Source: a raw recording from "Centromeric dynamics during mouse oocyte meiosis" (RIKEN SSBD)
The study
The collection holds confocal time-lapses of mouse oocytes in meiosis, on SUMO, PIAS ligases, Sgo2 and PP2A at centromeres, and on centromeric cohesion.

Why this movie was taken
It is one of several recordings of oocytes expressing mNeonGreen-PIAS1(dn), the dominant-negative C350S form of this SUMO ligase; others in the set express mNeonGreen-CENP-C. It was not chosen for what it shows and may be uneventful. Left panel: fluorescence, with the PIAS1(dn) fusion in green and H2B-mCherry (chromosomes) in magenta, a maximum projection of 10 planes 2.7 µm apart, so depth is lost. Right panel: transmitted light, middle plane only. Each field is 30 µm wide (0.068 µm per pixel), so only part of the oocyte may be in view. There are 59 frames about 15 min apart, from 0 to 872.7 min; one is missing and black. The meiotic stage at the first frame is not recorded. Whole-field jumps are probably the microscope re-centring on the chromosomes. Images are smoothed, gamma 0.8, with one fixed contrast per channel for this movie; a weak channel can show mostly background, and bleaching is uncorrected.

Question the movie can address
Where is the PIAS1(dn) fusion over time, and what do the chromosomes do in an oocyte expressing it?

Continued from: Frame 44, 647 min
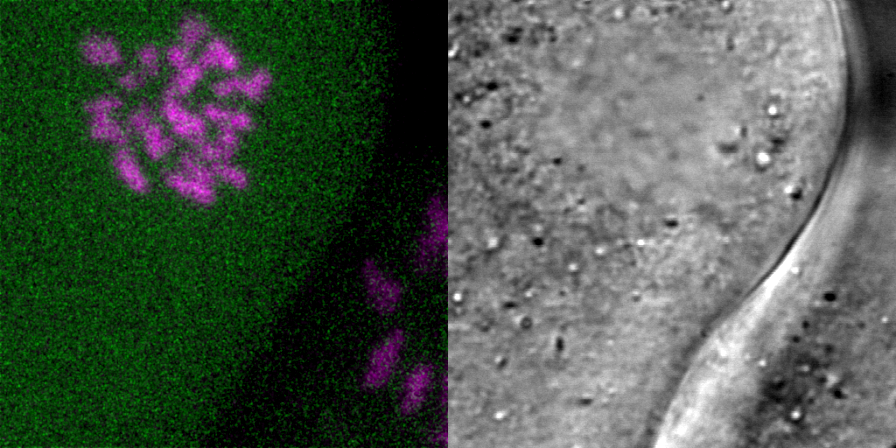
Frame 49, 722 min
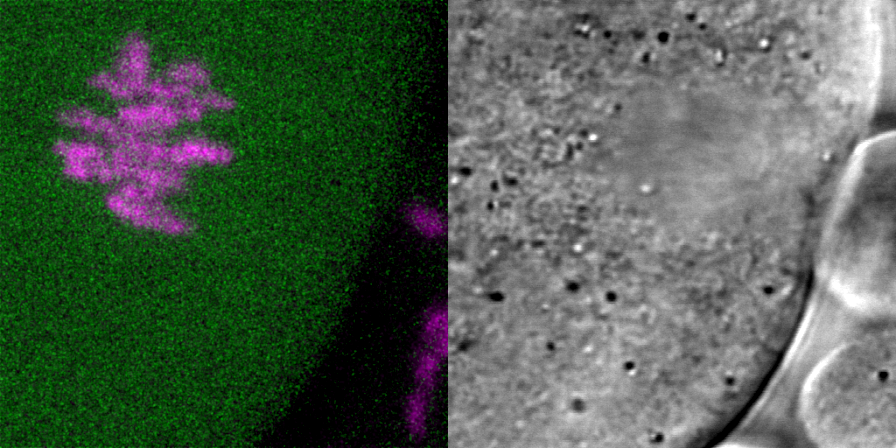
The oocyte remains in meiosis II before anaphase, and its chromosomes are acquiring a shared direction. Through 692 min the rods shuffle within a roughly constant spread. By 707 min several lie parallel, and at 722 min most point toward the nearest cell edge. Opposing microtubule attachments at sister kinetochores could produce this. Faint striations in the organelle-poor zone modestly support a spindle, although its poles are not visible. The set is still about 12 by 13.5 µm, so this is a tilted plate or incomplete congression, not a compact edge-on plate. Crowding prevents a reliable count.

The first polar body has probably fragmented or divided. Two rounded bodies now border the oocyte, apparently with unequal shares of H2B chromatin: one clump and an elongated mass about 8 µm long. That clump stayed apart from 662 min, so the second body may have formed earlier, out of plane. PIAS1(dn) remains diffuse in the oocyte, without chromosomal enrichment.

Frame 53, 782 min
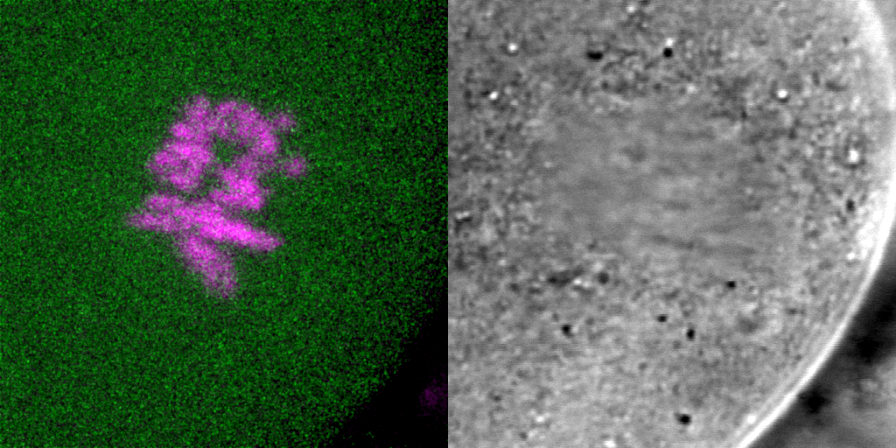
The oocyte is still in meiosis II before anaphase, with modest signs of a spindle but poor chromosome alignment. Through 767 min faint streaks in the organelle-poor zone run beyond the chromosomes toward the nearest visible cell edge, where no H2B lies, so they are probably spindle fibres rather than chromosomes. They are fainter and less ordered than the fibres of the meiosis I spindle. By 782 min most remaining streaks overlap the chromosomes, so fibres can no longer be told apart, and neither pole can be pinpointed.

Many rods follow this direction through 752 min, as expected if sister kinetochores are pulled from opposite sides. The order then partly breaks down: by 767 min two rods point crosswise, and an open ring with a gap of 2–3 µm forms in one half. The set still spans about 12 µm along the rods, so there is no tight edge-on plate. In untreated mouse oocytes, congression in meiosis II takes about 70 min (PMC6680117), so incomplete or unstable attachment is possible here; a tilted plate could look similar. Crowding prevents a count.

PIAS1(dn) remains diffuse. Polar-body chromatin leaves view as the cells shift, which does not show degradation.

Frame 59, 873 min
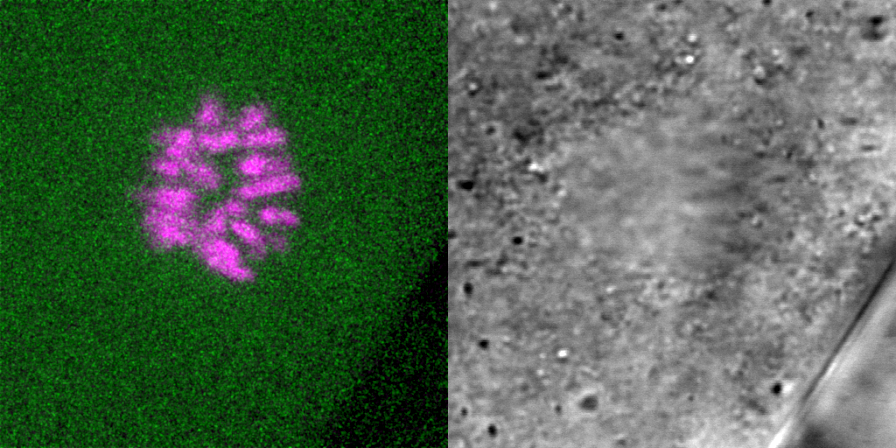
The oocyte ends the recording still in meiosis II before anaphase: its chromosomes have re-sorted, and no second separation is visible. Between 797 and 843 min most crosswise rods disappear and most point roughly toward the nearest cell edge. A gap opens by 858 min, and at 873 min the set forms a rosette about 11 by 13 µm around a 2–3 µm-wide centre, several rods pointing outward. This fits a prometaphase ring or tilted plate, probably ordered by microtubules and arm-directed forces. About 17–20 bodies are distinguishable. The dark streaks in transmitted light now overlap several outward-pointing rods, so these are chromosomes rather than fibres, and the spindle axis is uncertain.

Absence of anaphase II about 6 h after anaphase I fits normal metaphase II arrest, where Emi2 inhibits APC/C. The loose set fits it less well, because untreated mouse oocytes align their meiosis II chromosomes roughly 2.5 h after anaphase I begins (PMC6680117). A plate that stays tilted, delayed alignment, or some sister pairs that have lost cohesion and cannot bi-orient could each explain it; sister cohesion is not resolved here.

PIAS1(dn) stays diffuse, and its cytoplasmic signal is now at its brightest since envelope breakdown, with none concentrated on chromosomes. Its effect cannot be judged from this oocyte alone, though it completed meiosis I.

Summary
A mouse oocyte halts in prophase I until CDK1 activity rises; microtubules then sort its bivalents, and separase releases the homologues. This oocyte began with an intact germinal vesicle full of PIAS1(dn). Its nucleolus had shrunk and the envelope was probably leaking by 45 min, and the barrier was gone by 60 min. The chromatin resolved into compact bivalents by about 105 min, which scattered across some 27 µm by 120–135 min. They gathered from 196 min, shared a slanted axis around 256–271 min, and formed a plate that was recognised as it turned edge-on at 451–466 min, when spindle fibres became visible. Homologues had separated by 497 min, a cleft was visible by 557 min, and a polar body was distinct by 572 min. Chromosomes re-entered meiosis II as separate bodies by 587 min. The oocyte set showed about 20–24 bodies or lobes at 647 min, and at 873 min it was an open rosette without a second anaphase. A tilted plate in metaphase II arrest, delayed alignment and some loss of sister cohesion all remain possible.

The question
The movie answers it partly. PIAS1(dn) is nuclear at 0–45 min, without clear enrichment on chromatin. From 60 min it is diffuse, with none detectable on chromosomes through 873 min, whereas CENP-C spots are plain in other oocytes of the set. At 497 min it is briefly stronger between the separating sets. A very small centromeric pool could still be missed. Chromosome behaviour is well shown: bivalents individualise (105–135 min), align (451–466 min), separate (497 min) and remain condensed in meiosis II (617–873 min). PIAS1(dn) therefore did not block meiosis I here. In the other oocytes examined, one of two carrying PIAS1(dn) and one of three expressing CENP-C instead also divided, so division or its absence cannot be ascribed to the mutant. Whether sisters stay paired after anaphase I, the step most relevant to centromeric cohesion, is not resolved; it needs a centromere marker and chromosome spreads, with evidence of reduced SUMOylation.

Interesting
1. The diffuse fusion signal climbs steadily after envelope breakdown, about fivefold on the display scale by 873 min. Two other PIAS1(dn) oocytes show the same rise; the diffuse signal stays flat in CENP-C oocytes, though they are scaled separately. I am sure of the rise, and think continued synthesis the likeliest cause. Blocking translation late in meiosis would test this.

2. The meiosis II set never became a compact edge-on plate in over 6 h, although untreated mouse oocytes align by roughly 2.5 h after anaphase I begins (PMC6680117). A dividing CENP-C oocyte did show a narrow edge-on plate, about 8–9 µm thick, against at least 11 µm here. This could be tilt, slow alignment, or single chromatids, which form after meiosis I when centromeric cohesin is lost (PMC8629431). I am sure of the loose set, unsure of the cause. A centromere marker with full depth data would separate these. By contrast, the wide scatter in prometaphase I also occurs in CENP-C oocytes.

3. Polar-body chromatin scattered by 617 min while the oocyte set stayed grouped, and by 722 min two bodies apparently held unequal shares. Another PIAS1(dn) oocyte shows similar scatter. The polar body may lack an organised spindle and have fragmented. I am fairly sure of the scatter, less of fragmentation. Whole-cell imaging with membrane and tubulin markers would test it.

